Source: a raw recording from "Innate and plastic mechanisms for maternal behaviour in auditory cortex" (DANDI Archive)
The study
The authors imaged calcium in excitatory or inhibitory neurons of the auditory cortex of female mice while playing pure tones, recorded pup distress calls, or calls morphed to be faster or slower. They ask how much of the cortex's sensitivity to pup calls is innate and how experience with pups and oxytocin shape it.

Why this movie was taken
It is one of many recordings made to compare sound responses across animals, sounds and stages of co-housing; it was not chosen for what it shows. Mouse NV65 (C57BL/6) was a virgin female co-housed with a mother and litter while slowed pup calls were played, imaged in vivo 24 h after she first retrieved pups. Pure tones in half-octave steps were played during the recording; their times are not stored. Two-photon imaging of a calcium indicator (type not recorded) in excitatory neurons; a cell brightens as calcium rises with firing. One grey panel, 228 frames over 58.11 s (about 3.9 per second), an excerpt of a 1450-frame recording. Each frame is a running mean of 7 frames (1.8 s) with spatial smoothing, so brief events are blurred; fine flickering grain is photon noise. Contrast is fixed; motion and bleaching are not corrected. Scale is not recorded; the picture may be rotated or mirrored.

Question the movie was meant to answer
Do excitatory neurons in this field change their calcium signal while tones are played, and if so which cells, when and how strongly?

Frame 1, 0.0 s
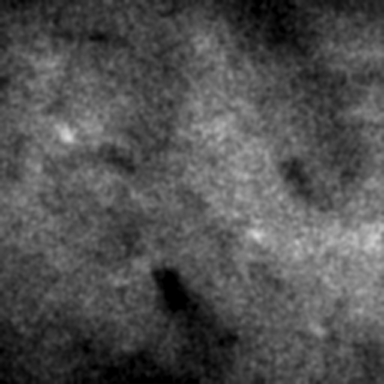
Excitatory neurons of the auditory cortex receive tone-driven input from the thalamus and from one another, while local inhibitory cells keep their firing sparse and brief. When such a neuron spikes, voltage-gated channels admit calcium, which binds the indicator and brightens the cell; pumps and buffers then clear it, usually over a second or so. In mouse auditory cortex generally, neighbouring cells often prefer different frequencies and many respond unreliably, so a tone series should recruit scattered cells rather than the whole field. Here the tones test which cells respond a day after this virgin female first retrieved pups, an experience that may have reshaped her cortical tuning.

At this moment most of the population looks quiet or only weakly active. Diffuse indicator signal, probably from densely packed dendrites and axons, fills the tissue and almost hides individual cell bodies. Three small compact spots stand out, one alone, another beside the brightest neuropil band, and a fainter one farther along; they could be active somata or processes, or simply structures rich in indicator, which one frame cannot decide. The dark elongated gaps are probably blood vessels, which carry no indicator or shadow the tissue beneath. Without stored tone times, any later brightening can be called activity, but not matched to a particular tone.

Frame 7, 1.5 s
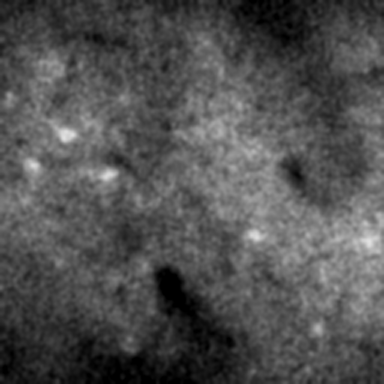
A small group of excitatory neurons probably fires here and takes in calcium, while most of the population stays near its resting level. Two compact structures emerge almost together, one bordering the thin vessel and one on the far side of the spot that already stood alone. Both strengthen by about 1 s and remain bright at 1.5 s, and that older spot also brightens modestly. Such a sparse group would fit shared tone-driven input or local recurrent excitation, but without tone times spontaneous firing fits equally well. The averaging would stretch even an abrupt rise into this gradual one, so the order of onset is uncertain.

A small shift in imaging depth is a serious alternative: over the same interval the vessel gaps change outline and a faint rounded patch, perhaps a soma, becomes clearer. If these spots fade while the vessels hold their shape, calcium transients become the better explanation.

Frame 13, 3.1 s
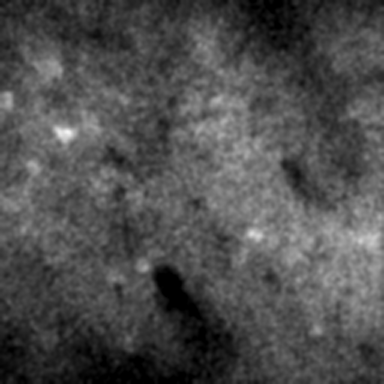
The two recently brightened structures lose signal, which could mean that two sparsely firing neurons, or their processes, have stopped spiking and are clearing calcium. The one bordering the thin vessel drops most by about 2.0–2.3 s and nearly merges with the neuropil; its partner fades more gradually and remains faintly visible. Decay within a second or so fits pumps and buffers removing calcium, though the averaging hides its true speed. The lone structure does the opposite: it gains about a fifth by 2.3 s and holds that level to 3.1 s. A fixed indicator content cannot explain such a gain, so this cell is probably firing a little, unless it is moving into better focus.

The test set earlier gives a mixed answer. The large vessel largely keeps its outline, but the smaller gaps change, including the one beside the fastest-fading structure, so a slight tissue shift could explain part of that loss. Two other small spots, one at the edge of the field and one beside the large vessel, become clearer from about 2.3–2.6 s. They may be newly active cells or structures moving into focus, and neither can be assigned to a tone.

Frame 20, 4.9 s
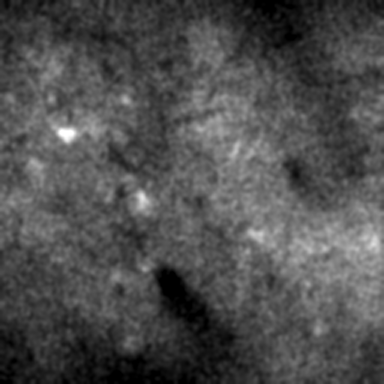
A neuron or process that was silent until now probably begins to fire and take in calcium. It lies about two cell widths from the structure that faded earlier beside the thin vessel, bordering a different small gap, so this is another cell joining in rather than the first one firing again. It is barely above the neuropil until 3.8 s, appears by 4.1 s and is clearly brighter from 4.4 to 4.9 s. The lone structure also gains signal, by about a quarter, and its core touches the top of the display range from 4.4 s. Different cells taking turns would suit sparse cortical firing, driven by tones or by local input, while most of the field stays near its earlier level.

Tissue movement remains a rival. Around 4.1 s the vessel gaps change outline, the gap across the field shortens, and fine streaks, perhaps dendrites, appear in the neuropil. Two tiny spots emerge near the lone structure over the same period, while the edge spot and the one beside the large vessel fade. Such simultaneous gains and losses fit a small change in focal plane, so the new brightening cannot yet be called a response.

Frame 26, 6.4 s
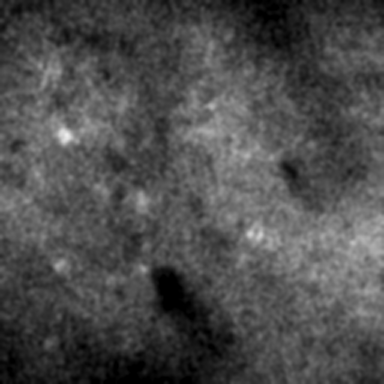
The newly active neuron or process probably had one brief calcium rise. Its signal keeps climbing to about 5.6 s, then loses more than half of its gain by 6.4 s. The bright phase lasts about 2 s, barely more than the 1.8 s averaging window, so the true event was short. Allowing for the averaging, the signal jumps to its peak within about a frame near 5.1 s and then falls over roughly a second. That lopsided course, abrupt rise and slower fall, is what calcium entry followed by buffering and pumping gives; a passing shift of the tissue would more often rise and fall alike. Firing is therefore the better reading here, though not proven.

The lone structure dims more gradually and loses its lateral extension, while its tiny neighbours fade. Meanwhile a small spot emerges away from them by about 5.9 s, and the structure beside the bright neuropil divides into a paired or ring-like form, perhaps a soma with a dark nucleus or displaced images averaged together. The vessel gaps change shape too, so movement still contributes, and no population-wide response appears.

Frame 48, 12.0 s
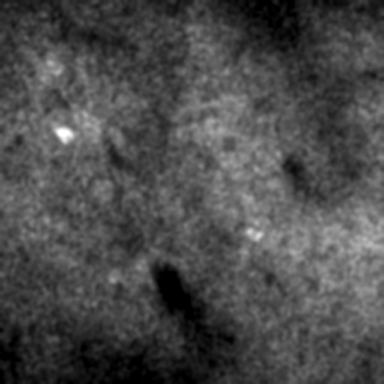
The neuron or process forming the lone structure probably fires and takes in calcium, the most convincing candidate response so far. It stays moderately bright through 8.2 s, dips to its lowest near 9.5 s, then brightens strongly from 10.0 s. Its core reaches the top of the display range by 10.2 s and is brightest around 11.0–11.5 s, so the true peak is partly hidden; it remains well above its earlier level at 12.0 s. A faint thin process in line with its tip also becomes traceable at about 10.2–11.3 s, which hints at a soma with a dendrite. The large vessel keeps its outline through this rise, so movement explains it less easily than the earlier changes. Because averaging stretches events by 1.8 s, one short burst with a decaying calcium tail would suffice, as would repeated firing; spontaneous and tone-driven spikes cannot be separated.

Focus may still contribute: a rounded patch beside it, perhaps a soma, is clearest at 8.2–9.2 s and becomes less distinct as the lone structure brightens. The small spot that appeared late in the previous interval fades within a second or so, so it was transient, whether from activity or movement. The structure beside the bright neuropil persists with little net change, and the surrounding field shows no shared rise, so any activity here is sparse.

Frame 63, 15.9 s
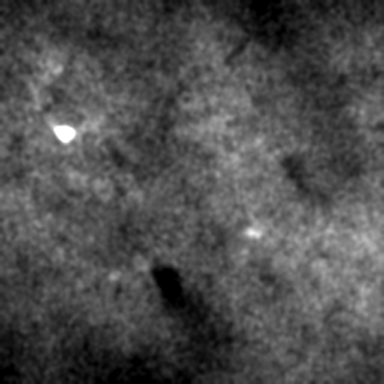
The lone structure is very probably an excitatory neuron firing a second, stronger burst, with calcium building on what remained from the first. Its signal stays well above baseline through 13.8 s, with only a small saturated core; by 14.6 s the saturated area has grown several-fold, to about twice that of the first burst, and it stays large, which hides the peak and any early decay. A single short burst now looks insufficient for the whole episode; renewed spiking fits better.

As it brightens, the cell shows a tapered, teardrop outline, and the thin process in line with its tip becomes clearer than in the first burst. It is about as large as the nearby rounded patches, so it is probably a soma with a dendrite filled by calcium-bound indicator. The process is fainter by 15.9 s, perhaps because thin dendrites clear calcium faster, or because focus drifts: small vessel gaps still change and a new thin one appears.

The large vessel stays in place and neighbouring cells show no comparable rise, so strong activity is confined to this neuron. Whether a tone drove it remains unknown.

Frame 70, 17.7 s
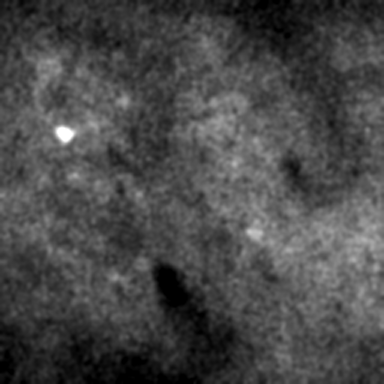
The bursting neuron has probably passed its peak and begun clearing calcium, though its level is still high. Its core stays at the top of the display range to 17.7 s, but the saturated area shrinks, the tapered tip shortens and the aligned process is now hardly distinguishable. Staying bright for about 3 s after the second jump is longer than the 1.8 s averaging alone can explain. Further spikes could sustain it, or a large calcium load could be draining slowly from a peak hidden above the ceiling.

The structure beside the bright neuropil also dims, mostly after 16.4 s, and its elongated form becomes broader and more even. That change of shape suggests a focal shift as much as falling calcium: the thin vessel gap that appeared earlier fades too, and another gap changes outline. A faint spot near the bursting neuron emerges by about 17.2 s, so it could be a newly active cell or one drifting into focus. The rest of the population shows no shared rise.

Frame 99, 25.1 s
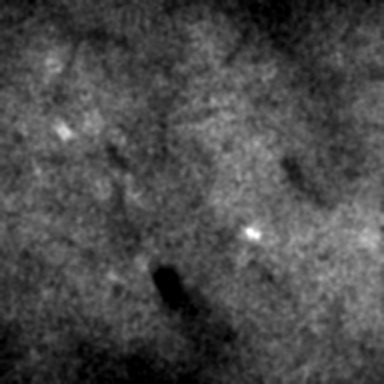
The bursting neuron is clearing its calcium, probably with one further round of spiking on the way down. Its signal eases to a low near 19.7–20.0 s, is back at the top of the display range by 20.2 s and stays there to about 22 s, then falls steadily to a modest level by 25.1 s. That last decline takes over 3 s, longer than averaging alone would give, and fits slow calcium removal.

The structure beside the bright neuropil follows another course: it sharpens around 20.2 s, fades and broadens by 22.5 s, then rises to saturation from 24.3 s as the other dims. It probably fires now, and the two cells look independently driven. Small vessel gaps still change, so focus may add to its sharpening.

Two other small structures brighten briefly around 22.3 s, one at the edge of the field, where a spot was seen near 2.6 s, and one at the far end of the bright neuropil. Each lasts about 2 s, little more than the averaging window, so each may be one short burst in a separate cell or process.

Faint ring-like patches, probably somata with indicator-free nuclei, become clearer nearby but stay dim. The bursting structure is slightly smaller and shows no dark centre, so my earlier identification of it as a soma is less certain; it could be the edge of a soma or a thick dendrite.

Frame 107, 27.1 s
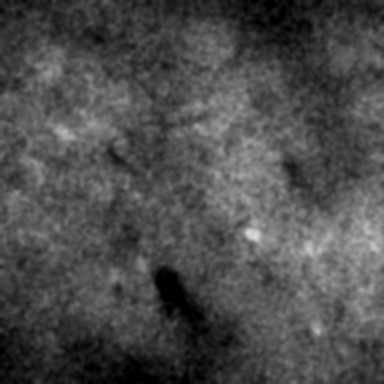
The structure beside the bright neuropil probably stops firing and begins to clear calcium, although a focal shift may explain part of its change. It stays saturated until about 25.9 s, then dims by 26.4 s, and its narrow two-lobed form becomes a rounder, more even patch by 26.9 s. It dimmed and broadened together twice before, around 17 and 22.5 s, and calcium removal alone should dim a cell without reshaping it. Yet, allowing for the averaging, the signal jumped within a frame or two near 25 s and fell over about a second, as a calcium transient would. Firing and refocusing both remain open.

The bursting neuron keeps draining and is now only slightly above the neuropil, extending its slow decline to about 5 s. Nearby ring-like patches lose their outlines and the gap across the field shortens, so some of this late loss may also be focal drift.

Meanwhile several scattered structures begin to brighten together. The faint spot far from both cells strengthens from 25.3 s, at the site already visible at 0 s; a diffuse patch emerges in the bright neuropil by 26.9 s; the structure that was bright at 1.5 s, near the bursting neuron, returns; and the neuropil across the field gains about 3%. Shared weak input could recruit them, but a dark gap appears next to the far spot, so a change of focus is equally possible.

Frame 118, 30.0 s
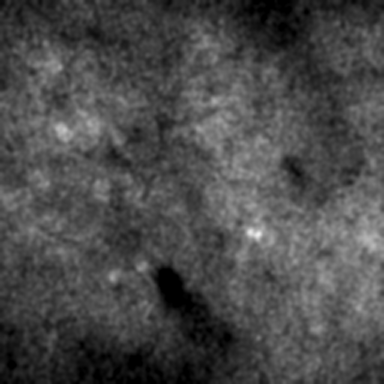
A weak, scattered rise passes through the tissue and fades, while the bursting neuron takes no part. The diffuse patch in the bright neuropil peaks as two small spots at 27.6 s, the structure that was bright at 1.5 s peaks at about the same time, the far small spot peaks near 28.2 s, and the neuropil across the field stands about 4% above its level at 26 s. Most of this is gone by about 29 s. Briefly shared input to several cells and processes could do this. A focal excursion is the rival: a thin dark gap is left beside the diffuse patch, and a faint process extends from the structure beside the bright neuropil between about 28.2 and 29.4 s, then nearly disappears.

That structure turns from a rounded patch back into two sharp lobes by 28.7 s without a large gain in signal. Its shape has now changed repeatedly, so it may be two closely spaced processes, or a soma edge, crossing the focal plane as well as firing at times. Two spots beside the large vessel sharpen.

The bursting neuron is at its lowest near 27.6 s and regains a little by about 29 s, far below its earlier peak. Renewed spiking is possible, but a neighbouring rounded patch, perhaps a soma, becomes clearer with it, so shared input and shared refocusing remain indistinguishable.

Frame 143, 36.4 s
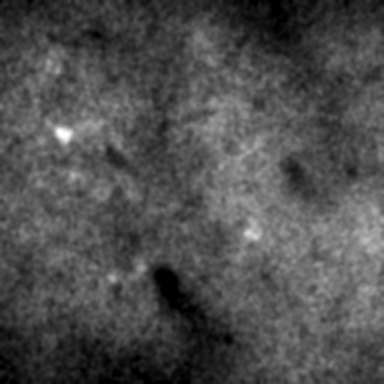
The bursting neuron probably fires again, in two steps, and a nearby cell joins the first. The neuron changes little up to 31.0 s, rises by about half to 32.5–32.8 s and slips back slightly by 33.5 s. A small spot beside it, probably another cell, rises from 31.2 s, peaks at the same 32.8 s and then weakens to about two thirds by 35 s. Starting and peaking together suggests shared input or a connection, though one focal shift could reveal both.

The neuron then climbs alone to the top of the display range by 35.3 s and stays there at 36.4 s, with only a small saturated core, so this round is weaker than the one at 15 s. The climb from 33.8 s is about as long as the 1.8 s averaging, but the two steps together last far longer, so more than one round of spiking is needed. The cell takes on its tapered outline by 33.3 s, while still only moderately bright, and then gains signal with little further reshaping, which favours calcium for the later rise.

Focus still contributes: the adjacent vessel gap sharpens and changes outline through 35.3 s, then fades, and a ring-like patch, probably a soma, is clear only around 34.3–35.3 s. The structure beside the bright neuropil dims and loses its sharp lobes, so no shared population response appears.

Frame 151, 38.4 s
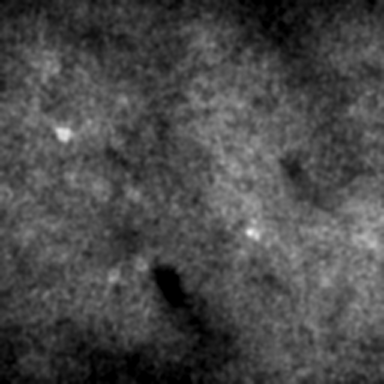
The bursting neuron has probably stopped intense spiking and begun clearing the calcium from its latest round. Its core leaves the top of the display range by about 37.4 s and dims steadily to 38.4 s, yet stays well above the neuropil. The cell keeps its position and most of its tapered outline, shortening only slightly at the tip, so falling calcium explains this better than the reshaping seen in the structure beside the bright neuropil. The slope matches the slow drain after the earlier burst, although 1.8 s averaging alone could account for much of so short a decline.

The plane is still drifting: the adjacent vessel gap narrows and fades, streaks in the neuropil disappear, and a dark gap emerges beyond the structure beside the bright neuropil. That structure again tightens into a compact spot as it brightens, which repeats the focal pattern. The two spots beside the large vessel become broader and rounder, perhaps small somata entering focus. No shared rise appears.

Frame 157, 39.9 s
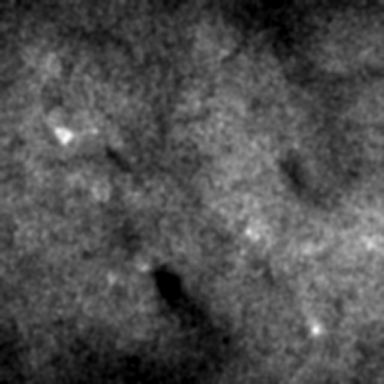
A neuron or process beyond the large vessel probably takes in a large pulse of calcium. It sits where a faint spot was visible at 0 s and strengthened around 28 s, so this is the same structure becoming active again rather than a new one. It had sunk almost into the neuropil; it appears at 39.4–39.7 s and is bright and compact by 39.9 s. Because only a few averaged frames can yet contain it, the underlying rise must be steeper and stronger than it looks, as a burst of spikes would produce. A bright structure abruptly entering focus would look the same.

It does not act alone. The patch in the bright neuropil, the spot at its far end and the structure that was bright at 1.5 s start to rise over the same half second, and the neuropil across the field gains about 5%. Several of these rose together near 28 s too, which suggests either recurring shared input or a recurring focal position.

The bursting neuron stops losing signal and regains some from about 38.9 s. Its tapered tip lengthens as a small neighbouring spot and a faint link between them emerge, perhaps a dendrite. The adjacent vessel gap and nearby ring-like somata sharpen too, so refocusing may contribute. The structure beside the bright neuropil dims and broadens again.

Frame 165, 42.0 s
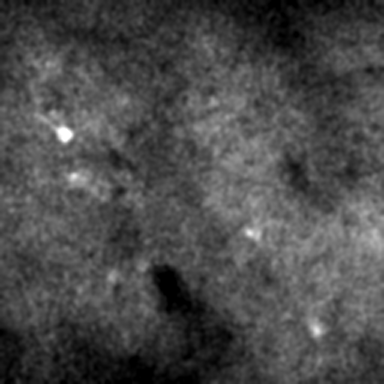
The neuron or process beyond the large vessel probably fires one short burst. It climbs to a saturated core by 40.4–40.7 s, holds to 41.5 s, then falls steeply through 42.0 s. Allowing for the averaging, it rises within about two frames near 40.3 s and falls over roughly a second, the lopsided course expected of calcium entry and clearance. Saturation and noise blur this, but a slow burst like the bursting neuron's is unlikely.

Several other small structures share its timing: the patch in the bright neuropil peaks at 40.7 s, the spot at its far end at 41.2 s and the structure that was bright at 1.5 s near 41.0 s, each for about 2 s, with the ring-like soma and the neuropil as a whole slightly brighter too. All fall again by about 42 s. This is the clearest moment of shared activity so far, and part of the same group rose near 28 s. A brief focal excursion could also reveal them together, so synchrony remains a candidate.

The bursting neuron stays out of step: it dims until about 41.2 s, then saturates by 41.7 s as a compact body with a thin aligned process, probably its dendrite, while the others fade. Renewed spiking is plausible, but a neighbouring spot emerges beside the ring-like soma and the adjacent vessel gap blurs, so refocusing may contribute.

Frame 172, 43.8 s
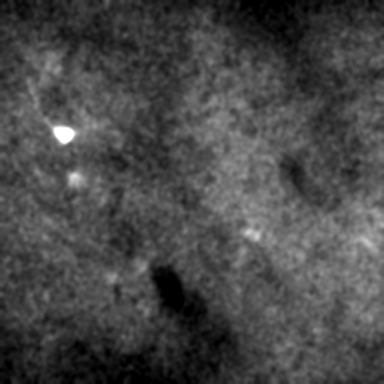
The bursting neuron is very probably firing strongly again, with calcium high enough to reveal its dendrite. Its saturated body widens until about 43.0 s and then holds, while a thin, bent process continuous with its tapered tip becomes traceable well beyond the body, clearest at 43.0–43.3 s and slightly fainter by 43.8 s. That continuity favours a soma with a dendrite over the soma edge or thick dendrite I suggested at 25.1 s, although saturation would hide a dark nucleus.

The neighbouring spot brightens into a compact, rounded body by 43.0–43.3 s, then dims by 43.8 s. It is the same cell that rose with the bursting neuron at 32.8 s, so the pair has now risen together twice, which makes shared input or a connection more likely. The neuropil across the field falls by about 3% meanwhile, so no general brightening produces this. The nearby vessel gap blurs and the large vessel gains a side lobe, however, so a focal shift may help to expose both the neighbour and the dendrite.

The neuron or process beyond the large vessel loses nearly all its remaining signal by 43.0 s. Its tail is no longer than averaging could produce, so a brief event remains sufficient.

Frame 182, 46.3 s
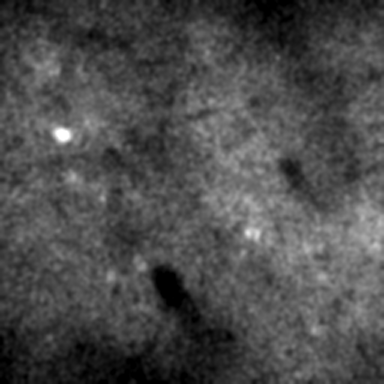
The bursting neuron has probably passed the peak of its latest round and is clearing calcium, from its dendrite before its body. The bent process is barely traceable by 44.3 s and gone by about 45 s, while the body only shrinks and keeps a saturated core to 46.3 s. In neurons generally, thin dendrites clear calcium faster because they have more membrane per volume, which would give this order; a dim process also sinks into the neuropil sooner. The early shrinkage, to 45.1 s, comes while the vessels hold fairly steady, which favours calcium.

The later part is less secure. By 45.6 s a thin dark gap, probably a capillary, appears in the bright neuropil, the large vessel's side lobe narrows, and the structure beside the neuropil splits into two lobes again, so the plane has shifted. The neuron's lost taper may partly reflect this.

The neighbouring cell fades mainly by 45.1 s, alongside the bursting neuron, so shared input remains possible but unproven. No wider response appears.

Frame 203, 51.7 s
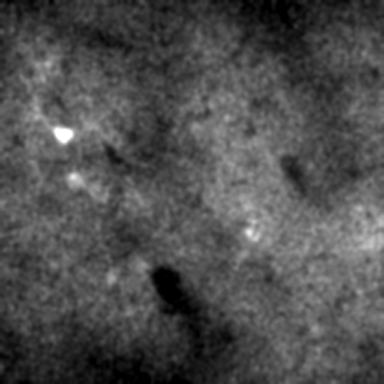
The bursting neuron has probably cleared most of its last calcium load and then fired another strong round, with its neighbour rising alongside. Its body leaves saturation after 47.6 s, falls by about a third within a second and is dimmest from 48.4 to 49.7 s, still above the neuropil; it then recovers by 49.9 s and saturates again from 50.2 s. The tapered outline is already back at 49.2 s while the cell is dim, so reshaping comes first and the later gain is better explained by calcium.

The neighbour, lost in the neuropil by 48.1 s, reappears by 49.7–49.9 s, peaks near 51.1 s and eases by 51.7 s. This is the third time the two have risen together, after 32.8 and 43.0 s, which strengthens the case for shared input or a connection. A recurring focal position could also reveal both: the adjacent vessel gap blurs at 49.2 s and then sharpens.

Part of the dendrite is faintly traceable by 49.9 s, before the body saturates, so focus also governs its visibility; my earlier inference of faster dendritic clearance is weaker. No wider response appears.

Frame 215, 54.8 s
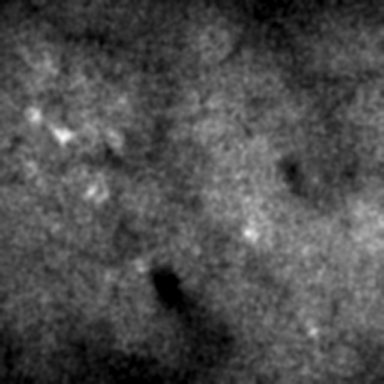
The bursting neuron has probably stopped its strong spiking and is clearing calcium, but a shift of the imaged plane may shape the later part of this decline. Its body stays saturated to about 53.8 s, shrinks quickly after that, and by 54.8 s is a smaller tapered form below saturation. The neighbour fades earlier, from 51.5 s, and is nearly lost by 53.8 s. Saturation could hide an equally early fall in the bursting neuron, so this order neither supports nor excludes shared input.

A compact spot in line with the dendrite brightens twice: modestly at about 52.5–52.7 s, then, after a dip at 53.8 s, more strongly by 54.8 s while the body dims. The ring-like soma beside the vanished neighbour rises in the same two steps. Two structures repeating the same pattern could share input; equally, the same tissue movement could bring both into focus twice. Calcium spreading from the body to the spot is less likely, because the spot peaks as the body falls.

From about 53.8 s the large vessel loses its side lobe, the vessel gap across the field changes outline, and several faint ring-like or rounded patches sharpen, probably somata with indicator-free nuclei, which favours some change of focus.

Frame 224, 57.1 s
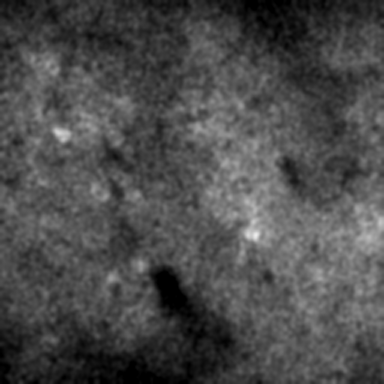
The bursting neuron probably has little further strong spiking and keeps draining calcium, though its residual signal stays above the neuropil to 57.1 s. Already below saturation, it loses its taper and about a fifth of its signal by 55.3 s, then dims only slightly as a compact body. This levelling could be slow clearance or occasional spikes.

The spot in line with its dendrite brightens to a peak near 55.6 s, fades by 56.3 s and is nearly gone by 56.8 s. Such a short bright phase fits one brief event stretched by averaging, so a separate cell may have fired. It has company: the ring-like soma, the structure that was bright at 1.5 s and the neuron or process beyond the large vessel all peak within about a second of it, then fade. A small group of cells sharing input would do this, as seemed possible near 41 s. A focal excursion would too, and the plane may be moving over the same time: a dark gap, probably a capillary, opens beside one ring, and the structure beside the bright neuropil regains two lobes with a faint process. The two readings cannot be separated here, and the neuropil as a whole hardly changes, so no population-wide response appears.

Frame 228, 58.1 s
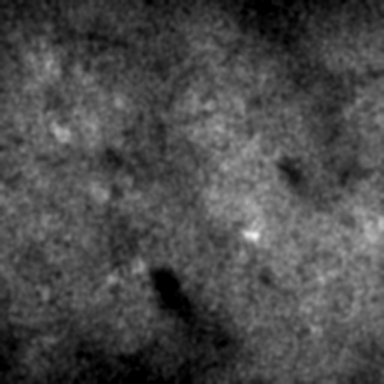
The bursting neuron clears much of its remaining calcium without strong new spiking, and nothing else clearly begins to fire. Its signal falls by about a third between 57.1 and 57.9 s, then holds just above the neuropil to 58.1 s, close to the lowest level it reached near 27.6 s. A short taper returns as it dims, whereas earlier the taper came with brightening. Falling calcium therefore remains plausible, but the softer outline means that defocus may contribute.

The plane may still be shifting: the structure beside the bright neuropil flattens from two lobes into one short bar and loses its process, the ring-like soma fills in, and the vessel gap across the field becomes shorter and broader. Two faint small spots appear by 57.9–58.1 s, too late and too weak to call active.

Across the excerpt, this neuron is the strongest candidate for repeated firing, in rounds lasting several seconds. Its neighbour is the next best, rising briefly with it three times. The other candidates last about 2 s each, some of them together, and none can be tied to a tone.

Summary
Excitatory auditory cortical neurons admit calcium when they spike and then clear it, while local inhibition generally keeps firing sparse. Most of this field stayed near its resting level. One neuron stood out. It was already visible at 0 s, gained signal to about 5 s, brightened strongly from 10.2 s and fired harder still at 14.6–16 s. After a recovery at 20.2–22 s, it drained to little above the neuropil by 27 s. Further rounds brought it to saturation around 35–37, 42–47 and 50–54 s, and it was dim again by 58.1 s. Rounds and declines lasting several seconds suggest repeated spiking followed by calcium clearance.

A bent process, probably its dendrite, was faintly traceable at 10–11 s and clearest at 43.0–43.3 s. A neighbouring cell rose with it near 32.8, 43.0 and 51.1 s. Elsewhere, small structures brightened for about 2 s each at different times, among them one at 4.4–5.9 s and one beyond the large vessel at 39.7–42 s. Several rose together near 27.7, 40.7 and 55.3 s. The two-lobed structure beside the bright neuropil changed shape as well as brightness, so focus and firing are hard to separate there.

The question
The movie answers this partly. At least one excitatory neuron very probably changes its calcium signal while tones are played: compare 0.0 and 30.0 s with 12.0 and 43.8 s, and its return to a low level at 58.1 s. The changes are large, but saturation hides their peaks and averaging blurs their onsets. Its neighbour is a good second candidate. Some brief events elsewhere, notably at 5 and 40.3 s, rise abruptly and fall over about a second once averaging is allowed for, as calcium transients do; focal shifts remain possible. The neuropil across the field swings by only a few percent, so no strong population-wide response appears, although small or brief responses could be missed.

Without tone times, the movie cannot show that tones caused any change, nor reveal frequency tuning or an effect of maternal experience. Another recording of this field in the same mouse, with tempo-changed pup calls instead of tones, argues for caution. The same neuron, there clearly a soma with a bent dendrite, also alternates between near-silence and saturating rounds, so this pattern is not specific to tones.

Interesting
1. One neuron dominates a quiet field with irregular rounds lasting seconds, during pup calls as well as tones. It may be spontaneously active, broadly responsive, or unhealthy from excess indicator. I am fairly confident of repeated activity, but not of its cause. Aligning all 1450 unaveraged frames to tone times, adding silent periods and recording its spikes would separate these.

2. Its neighbour rises with it in three rounds but hardly in the one at 10–12 s. In the other recording, too, it joins some rounds and not others. The pair could share input or be connected. Confidence is moderate, because focus could still reveal both. Motion-corrected volumetric imaging with a structural marker, then paired recordings, would test this.

3. Scattered small structures brighten within about a second of each other near 27.7, 40.7 and 55.3 s, while the dominant neuron is dimming or near a low. They may be a loosely synchronous group, perhaps driven by a sound, or structures revealed by the same tissue movement. Confidence in synchrony is low. Tone times and a calcium-insensitive second label would distinguish these.

